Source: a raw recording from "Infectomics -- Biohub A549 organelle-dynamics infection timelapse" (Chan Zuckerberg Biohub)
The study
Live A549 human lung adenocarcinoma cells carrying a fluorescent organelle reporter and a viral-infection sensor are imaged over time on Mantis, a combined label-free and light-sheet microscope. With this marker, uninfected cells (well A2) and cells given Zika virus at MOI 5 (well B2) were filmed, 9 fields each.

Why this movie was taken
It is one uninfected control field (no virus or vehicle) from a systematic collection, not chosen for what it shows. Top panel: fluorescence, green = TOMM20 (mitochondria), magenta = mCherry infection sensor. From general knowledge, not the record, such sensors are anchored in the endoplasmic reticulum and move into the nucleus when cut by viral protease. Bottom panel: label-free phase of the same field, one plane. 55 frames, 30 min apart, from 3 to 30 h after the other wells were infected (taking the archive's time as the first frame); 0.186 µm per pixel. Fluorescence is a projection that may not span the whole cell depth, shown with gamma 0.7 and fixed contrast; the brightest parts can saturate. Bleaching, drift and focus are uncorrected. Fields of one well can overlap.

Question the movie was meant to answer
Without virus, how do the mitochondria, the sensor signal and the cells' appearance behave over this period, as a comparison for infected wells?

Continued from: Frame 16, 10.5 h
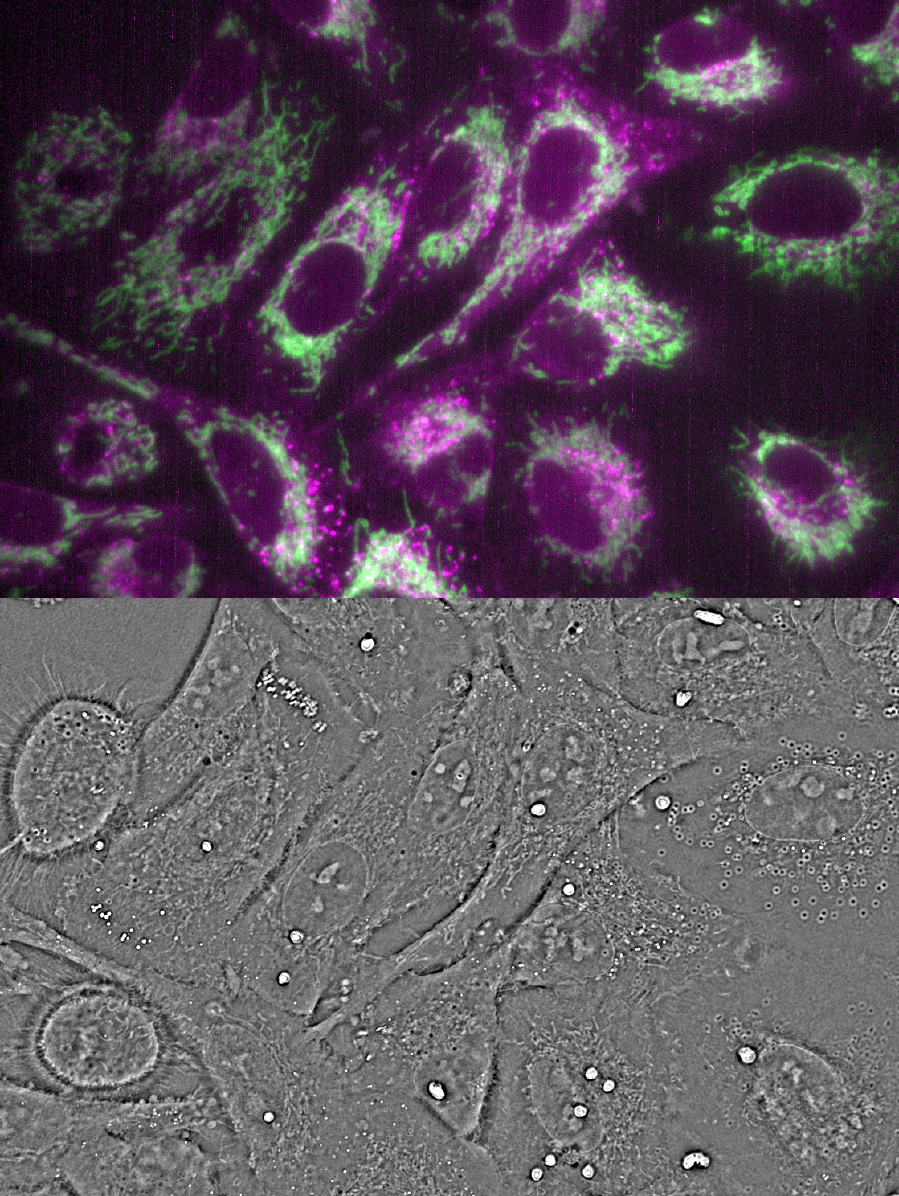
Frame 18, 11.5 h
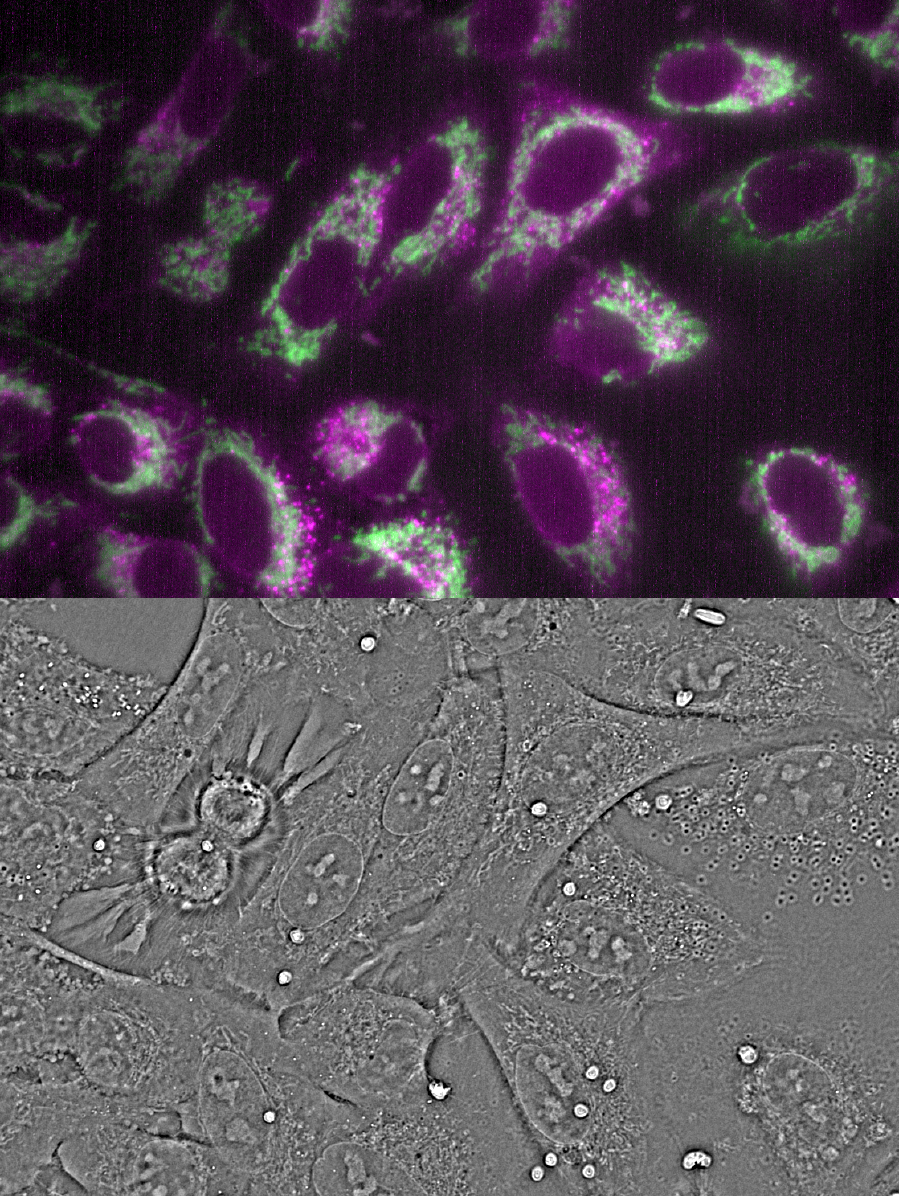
Mitosis is confirmed: both cells that rounded by 10.5 h have divided. At 11.0 h each is replaced by two separate mitochondrial masses and has already flattened. By 11.5 h the daughters visible in the field hold their mitochondria beside or around re-formed nuclei, so readhesion takes less than an hour.

A third cell, between them and the centre, loses its nucleus before its shape. At 11.0 h it is still spread with long mitochondrial threads, but its nuclear sensor haze has fallen to about half and phase shows no nuclear outline, so its envelope has probably broken down. By 11.5 h it is a pair of touching spheres, each about 13 µm across, in late division. Its mitochondria are shorter and shared roughly equally. Fans of retraction fibres extend from both ends along the division axis, which follows the mother's former long axis. In other cells such fibres help orient the spindle, probably here too.

The long-tailed cell holds its rear until 11.0 h, then withdraws its mitochondrial tip by over 15 µm. Nuclear sensor haze stays low in the re-formed daughter nuclei, so division does not mimic infection here.

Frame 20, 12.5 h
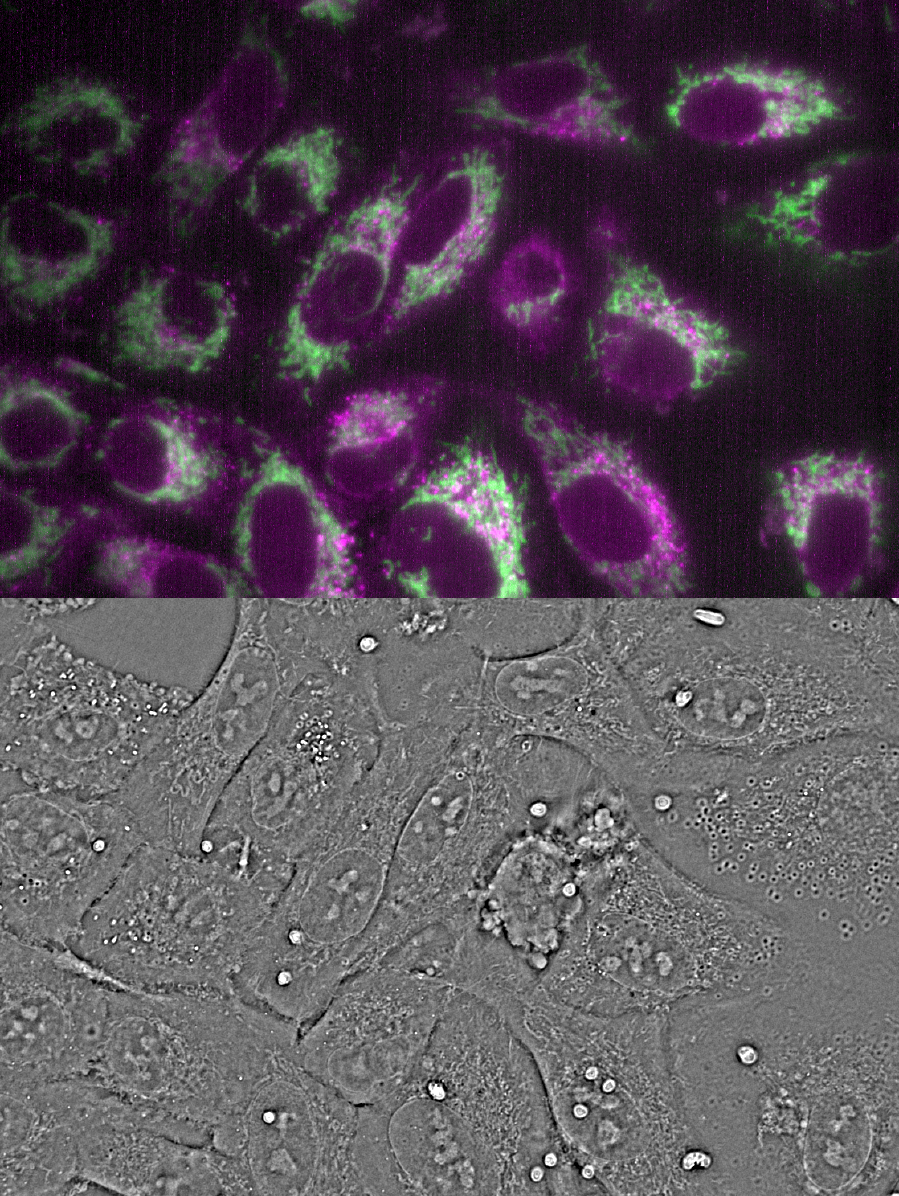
One cell right of centre is probably dividing, and it blebs vigorously as it does so. At 11.5 h it is well spread, with TOMM20 threads ringing a large nucleus. By 12.0 h it has contracted onto retraction fibres, phase shows no nuclear outline, and the sensor haze at its centre has halved while neighbours' nuclei keep theirs, as expected when the nuclear envelope breaks down. By 12.5 h phase shows a lobed, blebbing body with a second blebbing cluster beside it, probably two daughters of which only one lies within the fluorescence projection; its mitochondria curve around a compact centre where the haze is returning. Contraction and blebbing alone could also mean apoptosis, so these frames by themselves do not exclude death, but a nucleus that loses and regains sensor fits mitosis better.

The third division completes: by 12.0 h the daughters are separate and flat, and by 12.5 h nucleoli are visible as they crawl from about 11 to 27 µm apart along the division axis. Above the blebbing cell, a neighbour brings its nucleus about 13 µm further into the field, perhaps into vacated space.

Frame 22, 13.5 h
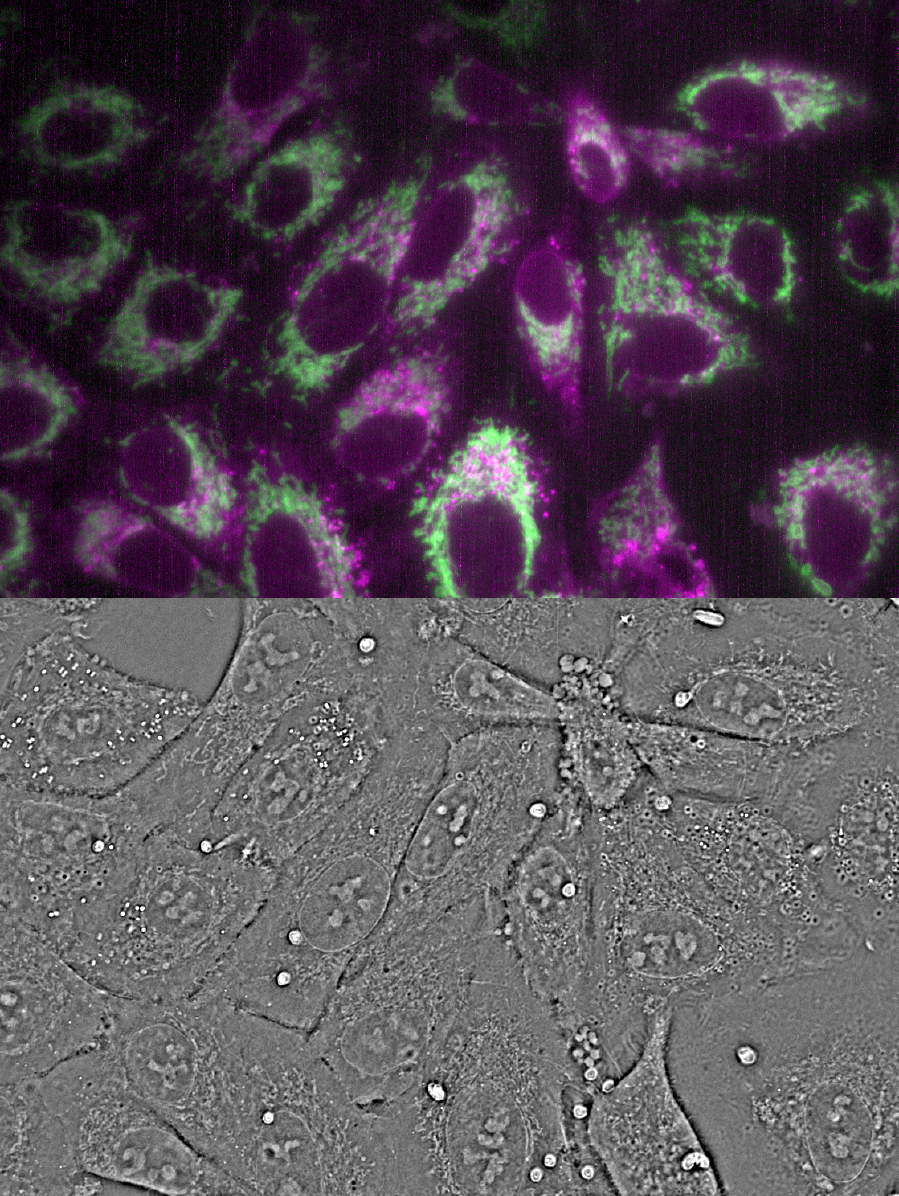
The blebbing cell has divided. By 13.0 h its main body holds filamentous mitochondria beside a re-formed nucleus, and a second small cell lies about 16 µm away. By 13.5 h both are flatter, with nuclei and nucleoli, though blebs remain beside the upper one. Cortical contraction can cause such blebs in dividing cells. The lower daughter's nuclear haze is about twice that of a neighbour, but its mother's nucleus already exceeded that neighbour's to nearly the same degree at 11.5 h, so most of it is probably an inherited sensor level; the small excess could come from thickness or sensor trapped as the nucleus re-formed.

The large flat cell divides quickly too. At 13.0 h it is a dome about 25 µm across on retraction fibres, its mitochondria short pieces around a dark centre. By 13.5 h two daughters have flattened about 20 µm apart, sharing mitochondria and refractile granules.

The upper cell is stretched to a thin bridge, with its nucleus on one side and a mitochondrial mass on the other. Below, another cell contracts into a tapered shape, baring substrate.

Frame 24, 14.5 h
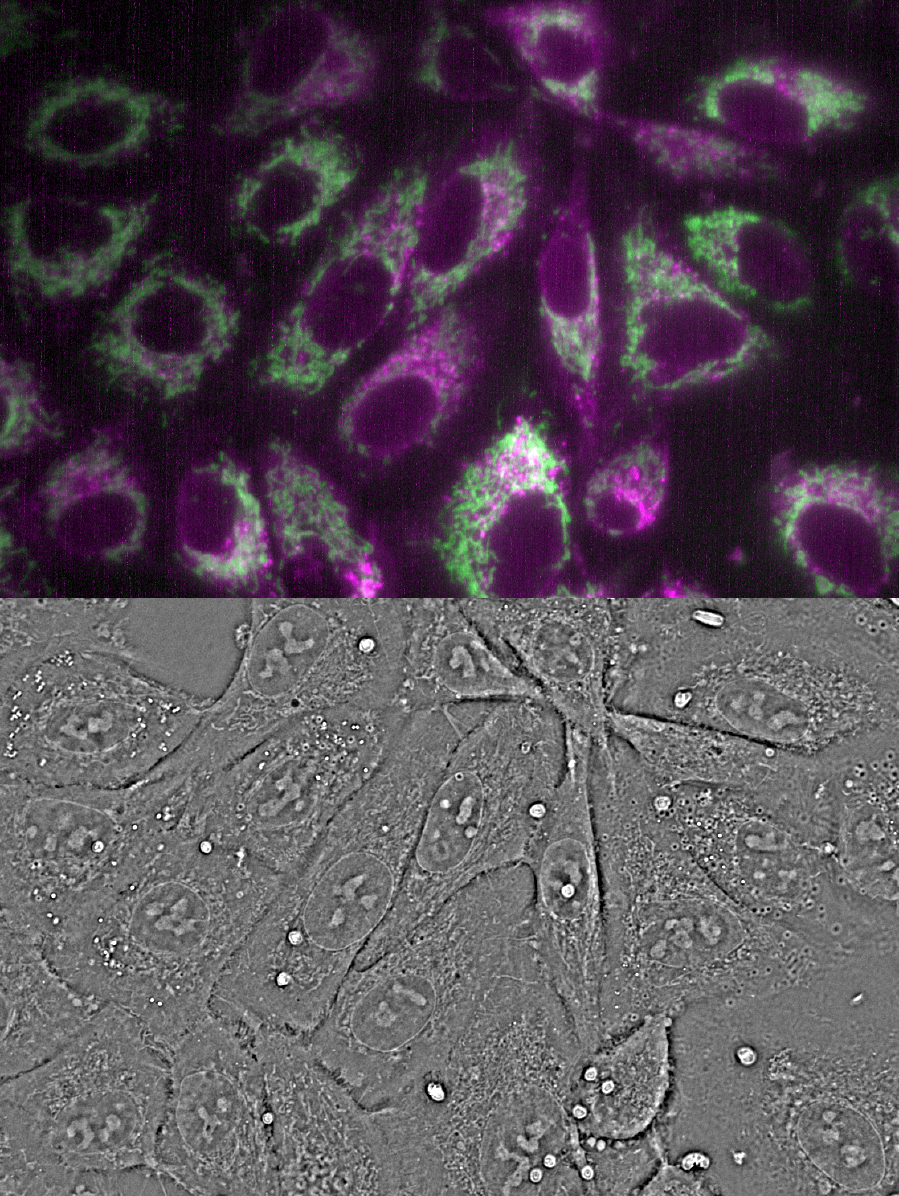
The cell that bared substrate near the lower edge rounds for mitosis and divides. By 14.0 h phase shows a dome about 17 µm across, with no nuclear outline and sensor puncta scattered through it. By 14.5 h one flattening daughter has a small nucleus, with puncta regathered beside it; the other probably lies at the field edge. Inheritance of puncta fits lysosomes regrouping around the microtubule centre, though aggregates could do the same.

The blebbing sisters have recovered. Their blebs disappear by 14.5 h and their nuclei move from about 22 to 38 µm apart. The upper daughter spreads, mitochondria ringing its nucleus, while the lower becomes a thin spindle, probably drawn out by its own traction or a lingering link. The lower nucleus's sensor haze settles to about its mother's level, still above its neighbour's, so any boost from division itself was small.

The large flat cell's daughters show nucleoli, and one shifts its mitochondria to one side.

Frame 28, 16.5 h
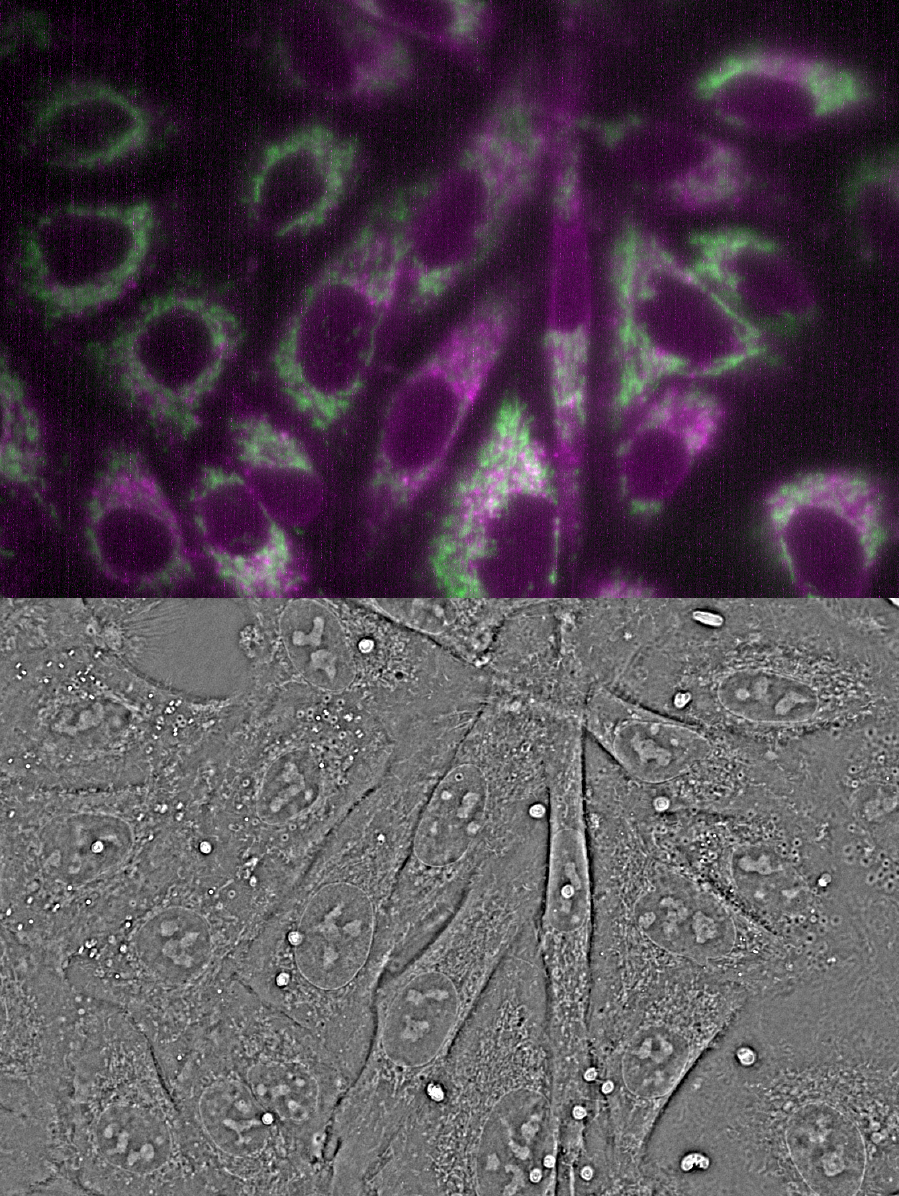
One cell completes an unusual squeeze: the nucleus of the bridged upper cell crosses the bridge and joins the mitochondria massed beyond it. It travels roughly 30 µm, mostly between 15.0 and 16.0 h, so that mass was probably the leading body rather than material left behind. Actomyosin contraction behind the nucleus and pulling through its cytoskeletal links could drive this.

Another lower-left cell divides. At 15.0 h it is a dome on retraction fibres, with mitochondria around a dark centre; by 15.5 h a daughter is flattening, its sister at the field edge. By 16.5 h that daughter lies against an older neighbour, so two nuclei of different origin now touch. The lower-edge daughter seen at 14.5 h spreads and its nucleus visibly enlarges, consistent with nuclear import after mitosis.

The spindle-shaped sister lengthens, stretching its nucleus and aligning mitochondria at both ends. Its nuclear sensor haze is steady, near the level its mother had before dividing, so a cell-specific amount of sensor explains its excess over neighbours better than a passing division effect. Focus softens at 16.5 h, so blurred mitochondria are not evidence of remodelling.

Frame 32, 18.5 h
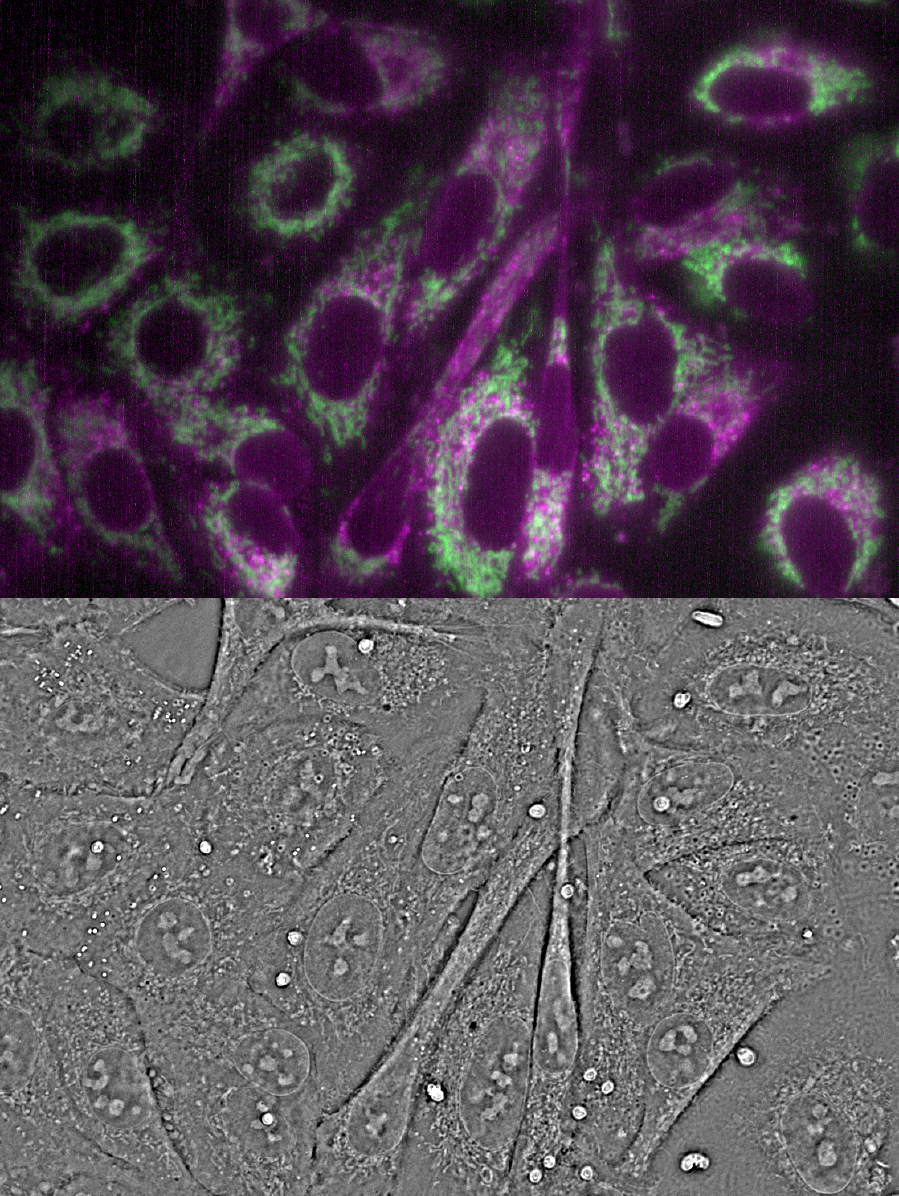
Two elongated cells now carry their nuclei the same way, down between their neighbours, each drawn out into a long strand behind. The spindle-shaped sister moves its nucleus about 26 µm, fastest in the last hour. A thin mitochondrial strand persists behind it until 18.0 h, then withdraws toward the nucleus, leaving a thread-like tail with sensor but little TOMM20. This favours its own traction over the lingering link considered at 14.5 h; actomyosin probably pulls the rear cytoplasm forward.

The cell to its left moves its nucleus about 19 µm while its other end stays put, stretching mitochondria and sensor into parallel strands, probably along microtubules. To the right, a neighbour's angular nucleus becomes oval between 18.0 and 18.5 h, probably as cytoskeletal tension or confinement eases.

At lower left, the recent daughter and its older neighbour keep their nuclei pressed together, each with its own mitochondrial mass. By 18.5 h a cell beyond the upper edge has extended a process along the small gap. Mitochondrial threads are resolved again from 17.0 h, confirming that the earlier blur was focus. Nuclear sensor haze stays low, and no cell visibly divides or dies.

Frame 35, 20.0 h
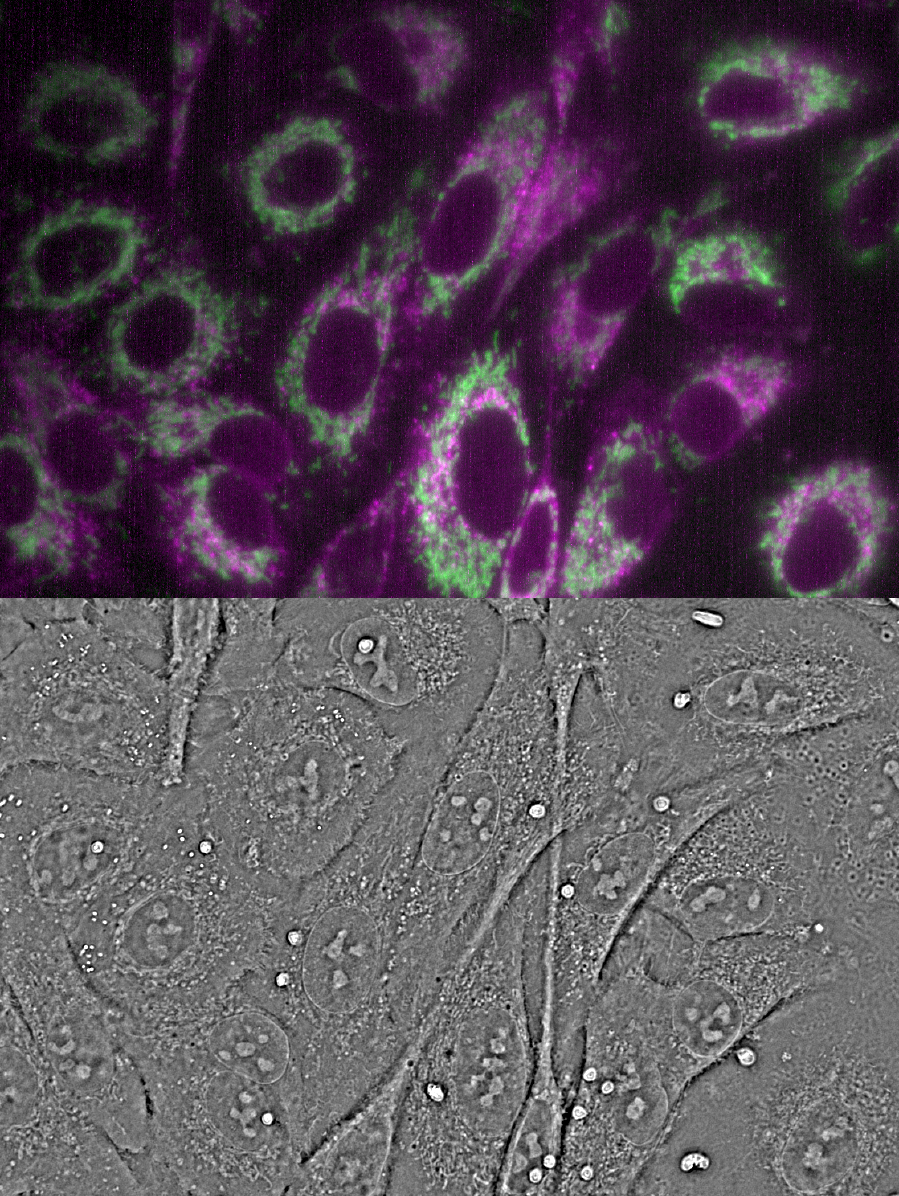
Cells in the centre swap places as one retreats and another fills in. The cell right of the spindle-shaped sister pulls in its upper edge by 19.0 h, its nucleus temporarily narrowing, and has carried nucleus and mitochondria about 25 µm away by 20.0 h. The cell above steers its nucleus roughly 17 µm into that opening, organelles ahead and a thin tail behind. Released contact or newly free substrate probably guides it.

The left elongated cell proves more complex than a body with a trailing tail: its far end gathers mitochondria and sensor into a broad fan, moving away from the nucleus, which drifts the other way. A narrow phase strand still joins them, so two competing fronts are likely, as in the earlier bridged cell; an overlapping second cell is possible.

The spindle sister's nucleus advances about 25 µm, mitochondria now lining its sides, while its tail holds. Nuclear sensor haze stays low, and no cell visibly divides or dies.

